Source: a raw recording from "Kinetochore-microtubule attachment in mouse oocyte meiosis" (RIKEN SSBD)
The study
The authors ask how the stability of kinetochore-microtubule attachments is regulated during meiosis I in mouse oocytes, examining stretching of the paired chromosomes (bivalents), Aurora B/C kinase and kinetochore phosphorylation.

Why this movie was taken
It is one of several raw recordings of oocytes with the same two markers, some at about 1 min intervals around 5-6 h into meiosis I, others at about 19.5 min intervals over the first 5 h. The record does not give the purpose of this one; nobody chose it for what it shows. Left, confocal fluorescence: Hec1-mEGFP (green, outer kinetochore) and tdTomato-CENP-C (magenta, inner kinetochore), a maximum projection of 35 planes 0.5 µm apart, so depth is lost. Right, transmitted light, middle plane only. 29 frames about 0.998 min apart, 0 to 27.95 min; 9 are missing and black. Field 27 µm, 0.060 µm per pixel. The stage at the first frame is not recorded. No treatment is stated; the meaning of "Nuf" in the file name is unsure. Whole-field jumps are probably re-centring. Images are smoothed, with fixed contrast; bleaching is uncorrected.

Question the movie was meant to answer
Probably, how do the inner and outer kinetochore markers lie relative to each other, and does this change over minutes at this stage?

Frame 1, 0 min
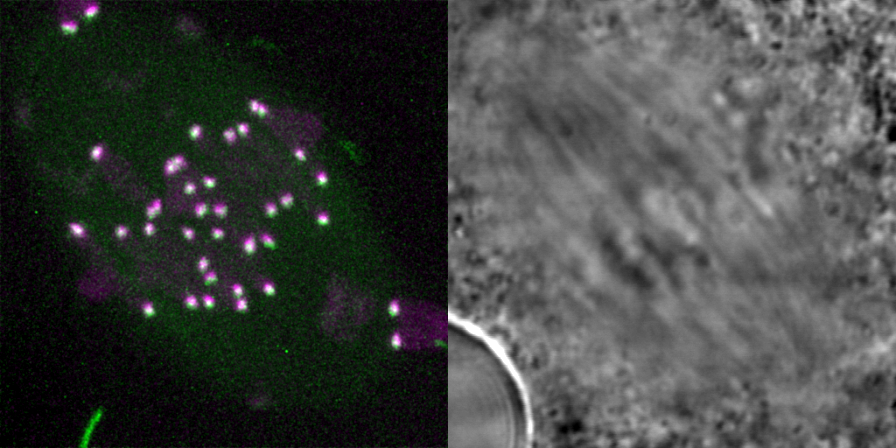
A mouse oocyte is in meiosis I, with its chromosomes paired as bivalents, normally twenty, each presenting one sister-kinetochore pair per homologue. CENP-C marks the inner kinetochore on centromeric chromatin, and Hec1, part of the Ndc80 complex, marks the outer layer that grips microtubules. In normal meiosis I, the homologues' kinetochores attach to opposite poles and tension stretches the bivalent. In other work, Aurora B/C phosphorylation of outer-kinetochore proteins, including Hec1 (Ser55 in mouse oocytes, PMC12056248), destabilises attachments, and stretching places kinetochores farther from the kinase. This recording can probe the layering of Hec1 and CENP-C over minutes, but not phosphorylation or attachment stability directly.

The oocyte already has a long, bipolar-looking spindle, seen as a fibrous, granule-poor zone in transmitted light and a diffuse Hec1 haze. Kinetochores carry both markers, so the outer layer has assembled. A shared channel offset shifts Hec1 the same way everywhere; with it removed, Hec1 averages about 30 nm poleward of CENP-C in each half of the main group, the order expected of kinetochores facing opposite poles. Most lie scattered through the central spindle rather than in a tight plate, suggesting prometaphase. Near each end of the haze sits a kinetochore pair, side by side with CENP-C-tinged chromatin extending outward. These are probably unaligned bivalents with both homologues held toward one pole, though univalents remain possible; the shared offset hides which way their Hec1 faces.

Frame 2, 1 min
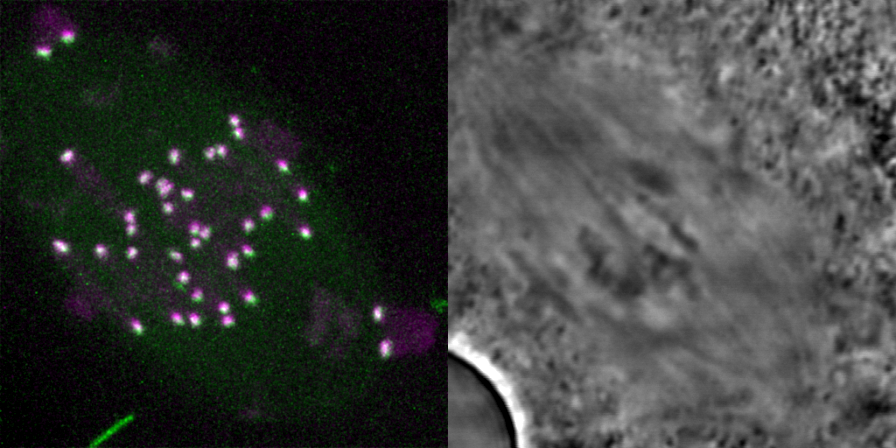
The spindle holds its arrangement over this minute while individual kinetochores are repositioned within it. The shared displacement is mostly a field shift, plus a tilt of a few degrees; the movie does not show whether the spindle turned within the cytoplasm or the oocyte rolled. With that removed, most kinetochores keep their neighbours, as expected if microtubules constrain them.

One kinetochore on the flank behaves differently. It comes about 1 µm closer to the pair at the near end of the spindle, its CENP-C-tinged chromatin trailing behind. This is probably poleward pulling through a kinetochore attachment, though flattened depth could distort the distance. A few central pairs also look closer together, which could be reduced stretch or simply tilt in depth.

Neither end pair moves inward to the main group, and their chromatin still points outward, supporting persistent misalignment. Elsewhere Hec1 and CENP-C remain overlapping, with no consistent change in layering.

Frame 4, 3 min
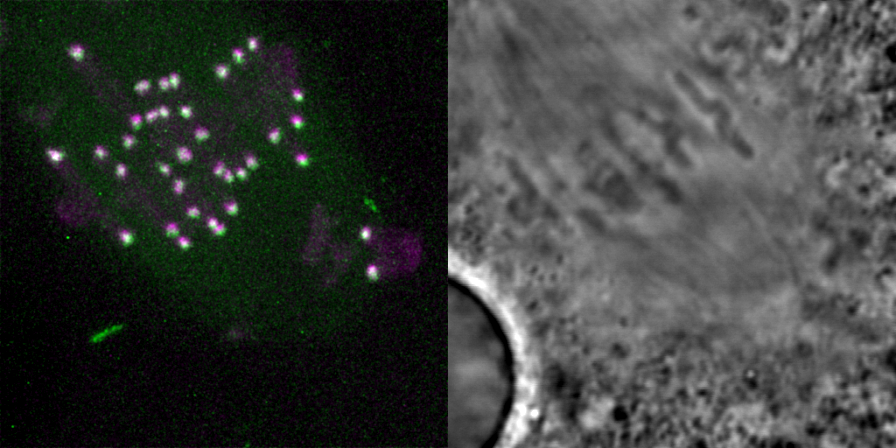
Bivalents at the spindle's flanks are held under steady stretch, which suggests many chromosomes already pull against both poles. At one flank, two kinetochores stay about 6.5 µm apart while CENP-C-tinged chromatin bulges outward between them. On the opposite flank, transmitted light now shows a thin chromosome body lying along the spindle axis, apparently spanning kinetochores near its two ends. It may look sharper only because the focal plane changed. I would therefore revise the "scattered" reading: many central kinetochores probably form two loose bands, one facing each pole, though unaligned chromosomes remain.

The outlying flank kinetochore continues poleward, coming about 0.7 µm closer to the near-end pair by 2 min and then slowing relative to its neighbour, with chromatin still trailing. That pair is outside the field at 3 min. The opposite end pair remains off the main group, its chromatin still outward. Hec1–CENP-C layering shows no consistent change. The whole array tilts a few degrees back, undoing the first minute's turn, so the spindle or oocyte rocks rather than turning steadily.

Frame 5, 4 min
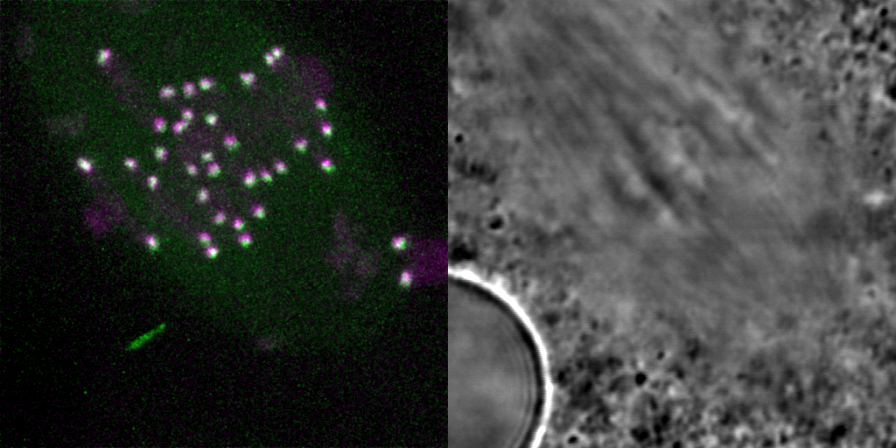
The spindle keeps its chromosomes under bipolar tension while individual kinetochores jostle by about half a micrometre. The stretched flank bivalent still spans about 6.2 µm, close to its earlier 6.5 µm. Several neighbouring kinetochores in the bands draw apart or together, probably through microtubule growth and shrinkage, though depth tilt could do the same. Transmitted light shows clearer striations along the spindle axis, probably microtubule bundles made visible by a different focal plane.

The outlying flank kinetochore has roughly stopped gaining on its pole relative to neighbours, so its attachment probably holds it in place. The end pair still in view has not congressed; it lies about 0.5 µm farther from the nearest main-group kinetochores, chromatin still outward. In the main group, Hec1 stays slightly poleward of CENP-C on each side once the shared channel offset is discounted, so the outer layer keeps facing the poles while kinetochores move.

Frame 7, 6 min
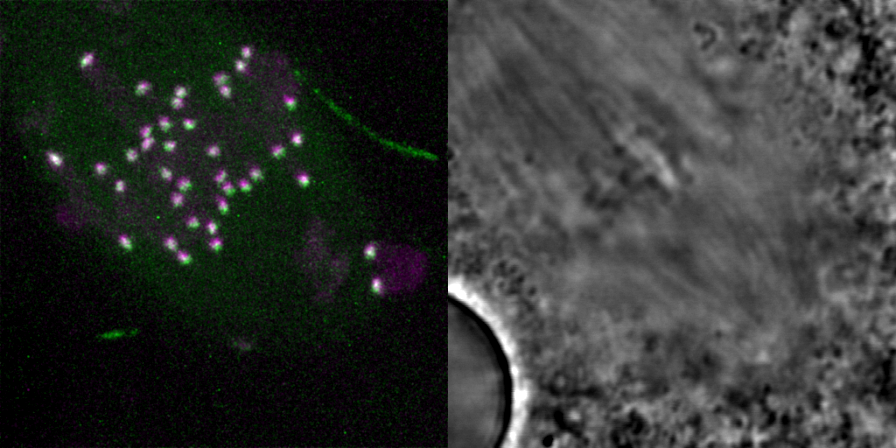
Kinetochores keep moving back and forth along the spindle without congressing further, so attachments hold position only loosely. After correcting for a field shift and a slight further tilt, the outlying flank kinetochore has slipped back from its pole by roughly 0.5 µm, closing on its nearest main-group neighbour from about 4.4 to 3.8 µm. My earlier suggestion that its attachment holds it in place is therefore too static; its microtubules probably lengthened, or its partner pulled harder, though movement in depth could contribute.

Near the opposite end, the closest flank kinetochore advances about 0.5 µm toward the unaligned pair. That pair keeps its distance from the rest of the group, its roughly 2.1 µm separation and its outward chromatin, so it has not congressed. The long flank bivalent returns from 6.2 to about 6.5 µm, suggesting fluctuating rather than declining stretch. Hec1–CENP-C layering shows no consistent change. The Hec1-channel rods and curved threads outside the spindle lack CENP-C, so they are not kinetochores; they may be filamentous assemblies of the tagged protein or particles drifting during the depth scan.

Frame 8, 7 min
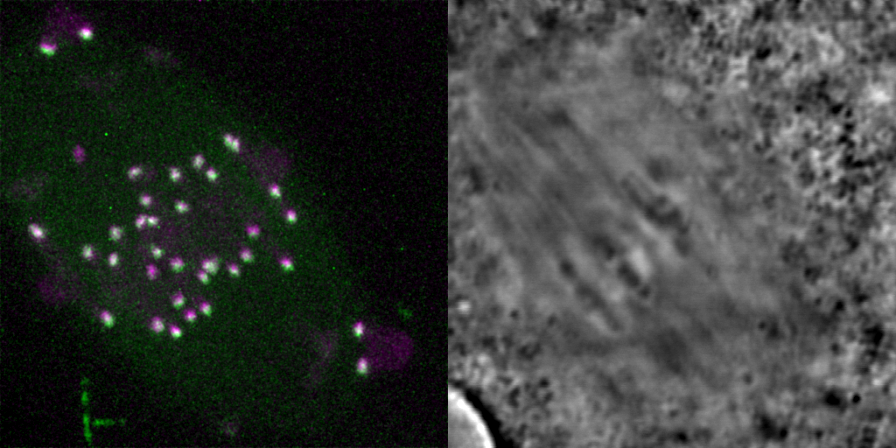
The spindle still fails to bring its two outlying end pairs to the equator, while kinetochores nearer the middle keep shifting along it. The near-end pair is back in view with chromatin still outward, but it has changed: its kinetochores have spread from about 1.6 to 2.5 µm since 2 min, perhaps because they are being pulled apart, though tilt could add. The opposite pair remains roughly 5.9 µm from its nearest flank kinetochore. Both therefore look persistently unaligned.

After correcting for the field jump, the outlying flank kinetochore has moved about another 0.9 µm from its pole, extending its earlier retreat, probably as its microtubules lengthen. It also dims, particularly in Hec1; leaving the imaged depth is likelier than sudden outer-layer loss, since most kinetochores keep both markers.

On one flank, kinetochores either side of a chromatin bulge come from about 4.0 to 3.5 µm apart, perhaps a brief drop in stretch or depth tilt. The long bivalent stays near 6.6 µm. Several axial chromosome bodies now show between spindle fibres in transmitted light, supporting bipolar stretch, although focus changed.

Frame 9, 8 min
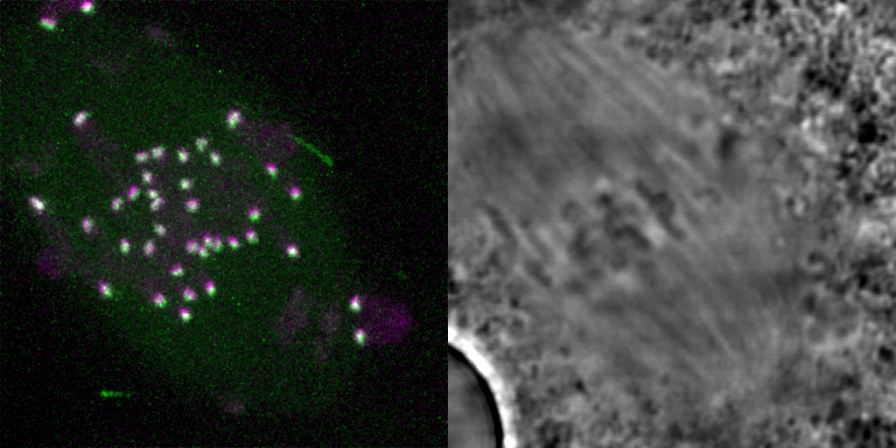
The spindle moves individual kinetochores back and forth without bringing its outlying pairs to the equator. Corrected for the field shift, the outlying flank kinetochore reverses its retreat and returns about 0.6 µm toward its pole, with faint chromatin again visible behind it. Both its markers have recovered, so the earlier dimming was probably loss of depth coverage rather than Hec1 leaving. Together the reversals suggest a back-and-forth oscillation, as attached microtubules shrink and grow, though movement in depth may add to it.

At the opposite end, the nearest flank kinetochore closes on the unaligned pair from about 5.9 to 4.9 µm, mostly by its own poleward movement. The pair keeps its roughly 2.1 µm separation and outward chromatin, so this is not congression.

The long flank bivalent stays near 6.6 µm, so its stretch holds while others shift. Axial fibres are clearer again after another focus change, and Hec1–CENP-C layering shows no consistent change.

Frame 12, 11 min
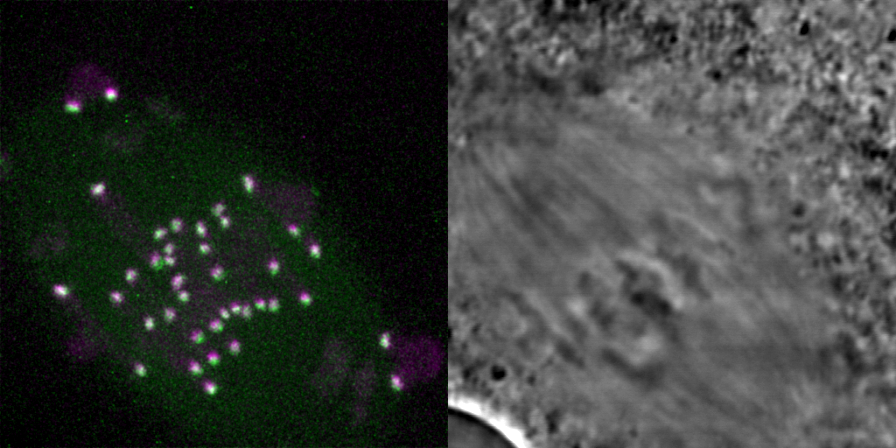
The spindle turns about 5-6° over three minutes, while its microtubules probably keep adjusting individual bivalents. The span between its two unaligned end pairs falls steadily from about 25.4 to 24.0 µm. The near-end pair accounts for some of this, coming roughly 0.6 µm closer to the nearest main-group kinetochores, but depth tilt or spindle shortening would look similar. Its chromatin still points outward, so congression is not established.

At the opposite end, the pair spreads from about 2.0 to 2.6 µm, so its earlier constant separation no longer holds; uneven pulling or tilt could explain this. The nearest flank kinetochore retreats about 0.5 µm from it.

In the main group, the band facing that end draws into a clearer row, and one closely spaced couple separates from about 1.4 to 2.3 µm, supporting the two-band, bipolar-attachment reading. The long flank bivalent remains near 6.7 µm. Hec1–CENP-C layering shows no consistent change.

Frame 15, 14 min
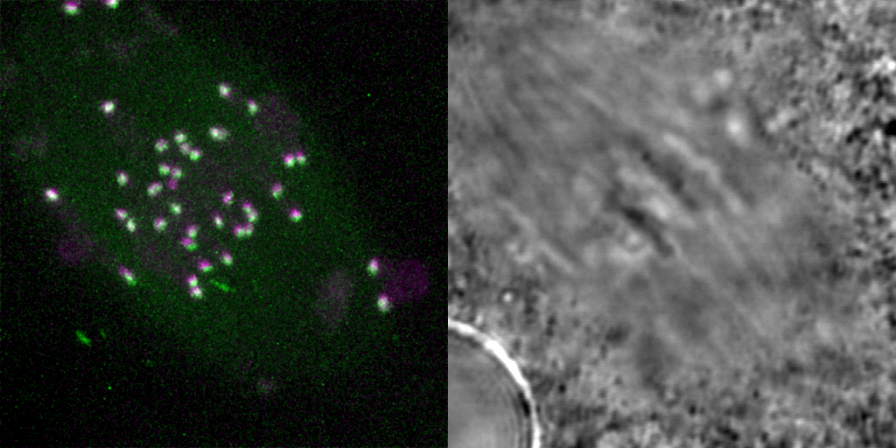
Microtubules keep shuffling kinetochores along the spindle, but neither outlying end pair congresses. The pairs are about 24.2 µm apart, close to the earlier 24.0 µm, so the decrease I reported has paused; the near-end pair is only partly in view. The opposite pair keeps its outward chromatin and narrows from about 2.6 to 2.3 µm, while the spindle turns roughly 3° back the other way, so the array is rocking rather than rotating steadily.

The outlying flank kinetochore has retreated about 1 µm from its pole and closed on the main group from about 4.6 to 3.9 µm, a further reversal fitting oscillation. On the opposite flank, two kinetochores once 1.8 µm apart now lie within 0.7 µm in projection.

The clear row at 11 min has broken into clusters, so that alignment was transient and weaker support for two bands than I suggested. The long bivalent still spans about 6.7 µm, and chromosome bodies lie axially among spindle fibres, still favouring bipolar stretch. One central CENP-C spot lacks clear Hec1; sequential-channel motion is likelier than outer-layer loss. Layering elsewhere shows no consistent change.

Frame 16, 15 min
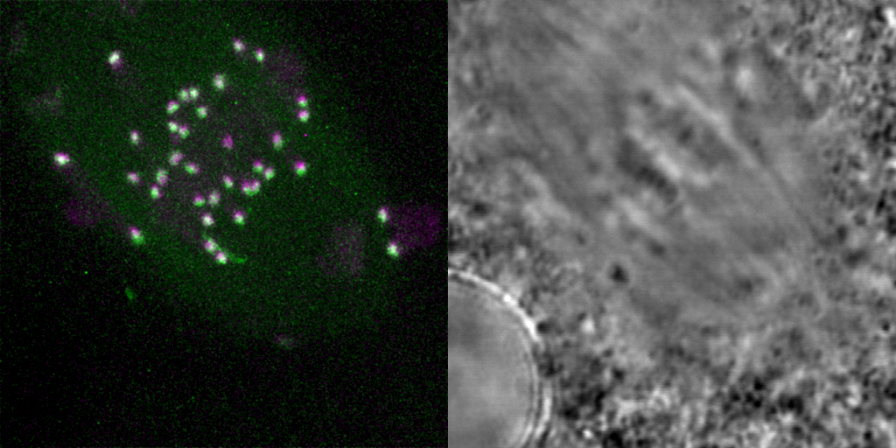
The spindle and its chromosomes swing together by about 2°, opposite to their turn over the preceding three minutes, while individual attachments keep readjusting; the movie still cannot separate spindle turning from a rolling oocyte. With that turn and the field shift removed, the outlying flank kinetochore reverses again, moving about 0.5 µm poleward. Its gap to the nearest main-group kinetochore opens from roughly 4.0 to 4.6 µm, with chromatin trailing. Another reversal fits oscillation on shrinking and growing microtubules.

On the far flank, two kinetochores lying across the field swing to a nearly upright arrangement while staying within about 1 µm, perhaps from unequal pulling or from tilt in depth. The long bivalent shortens only slightly, from 6.7 to 6.4 µm. The unaligned pair still in view keeps its outward chromatin, and its nearest flank kinetochore stays about 5.7 µm away, so it has not congressed.

A different central kinetochore now appears poor in Hec1, favouring a transient or imaging effect over progressive outer-layer loss.

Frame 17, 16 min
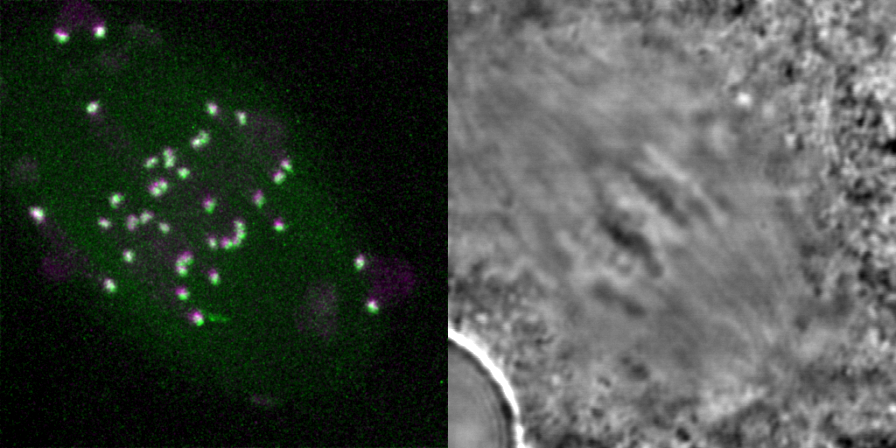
The spindle barely turns for this minute, while most of the main group, in both halves, moves about a third of a micrometre toward the opposite pole relative to the flank bivalent and opposite end pair. The outlying flank kinetochore does not follow: its gap to the nearest main-group kinetochore widens from about 4.6 to 4.9 µm. Microtubules are probably shifting the central chromosomes as a set while adjusting this attachment separately, though depth tilt could contribute.

The near-end pair is back in view, about 2.3 µm apart with chromatin still outward, so it remains unaligned. The opposite pair spreads from about 2.2 to 2.8 µm. The end pairs now lie about 22.9 µm apart, against 24.2 µm at 14 min, so their approach has resumed; tilt, spindle shortening or chromosome movement could each explain it. The long bivalent shortens slightly again, from 6.4 to 6.1 µm.

The central kinetochore that looked poor in Hec1 now shows clear Hec1 beside its CENP-C, supporting a transient effect. Chromosome bodies stand out along the spindle axis after refocusing, consistent with bipolar stretch.

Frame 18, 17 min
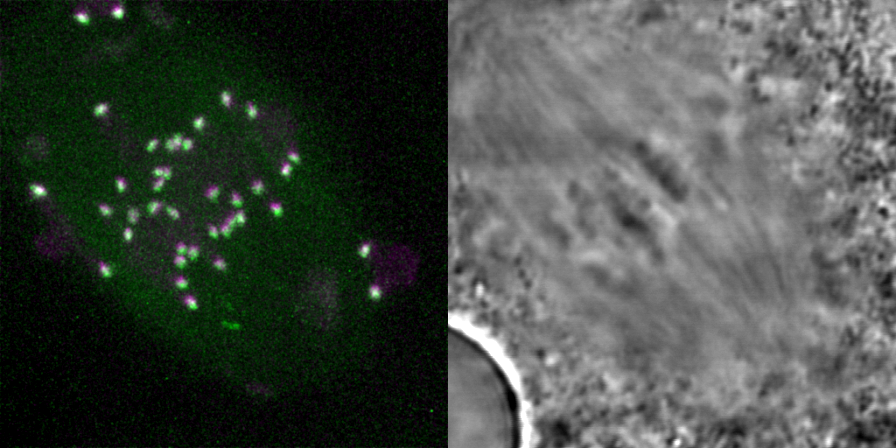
The outlying flank kinetochore is being moved back toward the equator in its largest one-minute reversal so far. It ends about 1.1 µm farther from the near-end pair (4.5 to 5.6 µm) and about 1.1 µm closer to its nearest main-group neighbour (4.9 to 3.8 µm). The matching changes on both sides strengthen the oscillation reading: its poleward microtubules probably lengthened while its partner pulled, though movement in depth could contribute.

The whole array swings by roughly 2-3°, back toward its earlier orientation, so the rocking continues after last minute's pause. The end pairs draw slightly closer, from 22.9 to 22.5 µm, but each keeps its outward chromatin, and the nearest flank kinetochore drops about 0.5 µm farther from the opposite pair. Neither has congressed. The long bivalent stays stretched at about 6.3 µm, so its recent shortening has not continued.

The Hec1 streak beside one flank kinetochore has separated from it, so it was not part of that kinetochore. Inner and outer layers show no consistent change.

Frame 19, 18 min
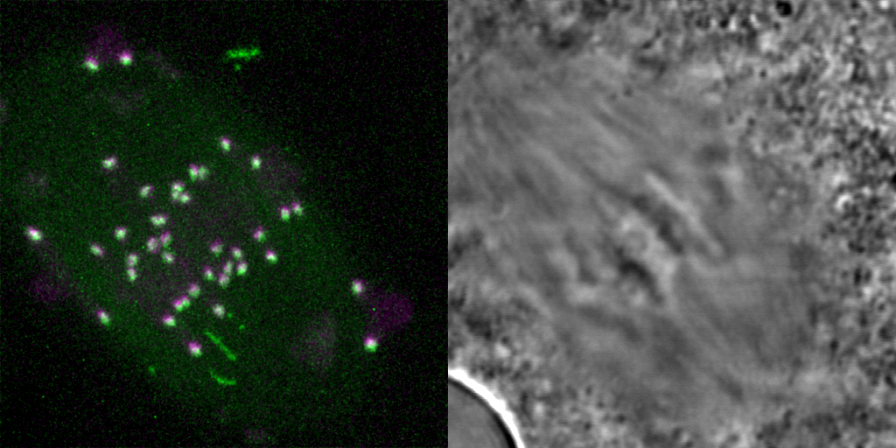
The outlying flank kinetochore keeps being drawn toward the equator, making this a two-minute retreat and its longest excursion so far. It lies about 0.4 µm farther from the near-end pair, while the gap to its nearest main-group neighbour narrows from about 3.8 to 2.8 µm. The two changes do not match this time, so the neighbour probably shifted as well, or depth tilt contributes.

The opposite end pair spreads from about 2.6 to 3.4 µm, its widest so far, probably from unequal pulling or tilt. Its chromatin, like that of the near-end pair, still points outward. The end pairs draw closer again, from about 22.5 to 21.7 µm, without either clearly joining the group.

The kinetochores facing the opposite pole form a clearer oblique row across the spindle, partly restoring the two-band picture, though the earlier row was transient. The long bivalent holds at about 6.5 µm. Hec1–CENP-C layering shows no consistent change.

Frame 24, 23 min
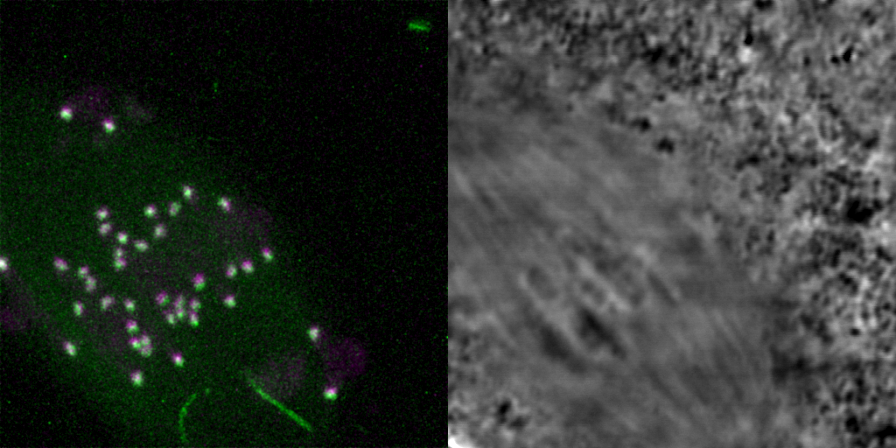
Microtubules are drawing the near-end pair toward the equator and swinging it round, while the opposite pair makes little headway. The span between pairs falls from about 21.7 to 20.4 µm, mostly because the near-end pair closes about 1 µm on the main group; the opposite pair stays about 5.4 µm from its nearest flank kinetochore. The long bivalent also holds near 6.5 µm, so tilt of the whole spindle explains this poorly; partial congression is likelier.

The line joining the near-end pair's kinetochores turns from about 55° to 30° off the spindle axis and lengthens from 2.0 to 2.7 µm. Its homologues are probably starting to be pulled toward opposite poles, though tilt in depth could add to the change. The opposite pair spreads to about 3.8 µm. Chromatin still points outward at both ends.

The outlying flank kinetochore has probably joined the band facing its pole, about 0.9 µm from a neighbour, though the unseen minutes make its identity uncertain. Array rocking has largely stopped. Hec1 stays slightly poleward of CENP-C in each half of the main group, as before.

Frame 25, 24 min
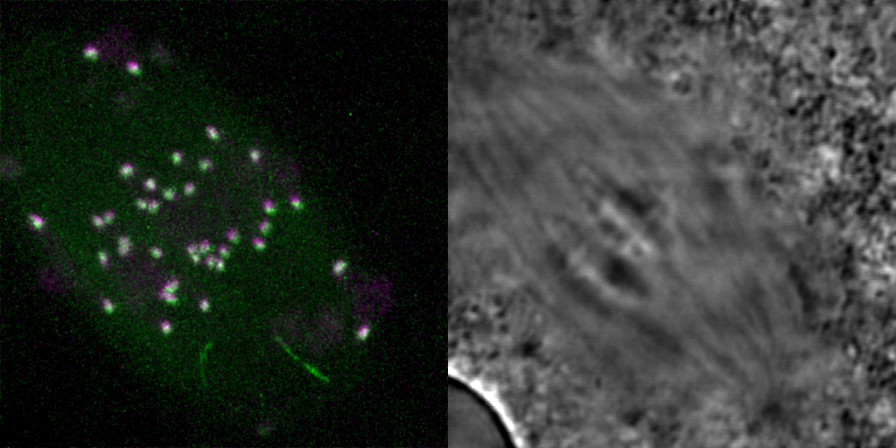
The main group shifts slightly toward the opposite pole, by about 0.3-0.4 µm, while the end pairs keep their spacing, about 20.4 µm. Attached microtubules are probably rebalancing the central chromosomes between the two ends. The opposite pair's gap to its nearest flank kinetochore falls from about 5.5 to 4.7 µm, whereas the near-end pair's gap to the group reopens from about 5.3 to 6.0 µm. The partial congression I inferred at 23 min is therefore less secure. The long flank bivalent shifts farthest, about 1 µm, yet spans about 6.7 µm, so both its kinetochores move together under sustained stretch.

The opposite pair widens again, from about 3.7 to 4.2 µm, and lies within about 25° of the spindle axis, where fibres curve in toward that pole. Its homologues may be pulled in opposing directions, weakening my reading that both are held toward the same pole; depth tilt remains possible. The near-end pair keeps its own near-axial tilt, about 25° off the axis and 2.8 µm apart. Hec1–CENP-C layering shows no consistent change.

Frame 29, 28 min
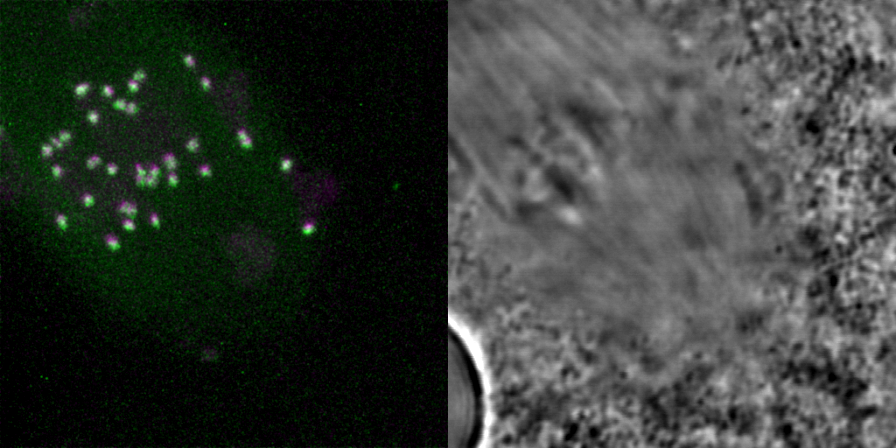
The unaligned pair at the opposite end is now drawing toward the main group, for the first time with a steady trend. Its gap to the nearest flank kinetochore falls from about 4.7 to 3.8, 3.2 and finally 2.8 µm. Most of that is the pair's own movement, partly equatorward and partly sideways, and the neighbour advances less. The span between end pairs shrinks from about 20.4 to 18.5 µm by 27 min, before the near-end pair leaves the field. The long bivalent does not shorten, at about 6.7-7.0 µm. The Hec1 haze itself looks about 2 µm shorter at 27 min than at 24 min, so spindle shortening or tilt may supply part of the approach.

The pair stays about 4.1 µm apart, within about 25° of the spindle axis, its chromatin bulging outward between the kinetochores as in the long flank bivalent. It probably moves as one stretched bivalent beginning to congress, but has not reached the equator. The near-end pair, 2.9 µm apart, has turned to within about 20° of the axis by 27 min, so it too is probably becoming bioriented.

No homologues have separated into anaphase. Across the movie, Hec1 stays slightly poleward of CENP-C in each spindle half, with no consistent change, while attachments keep repositioning chromosomes.

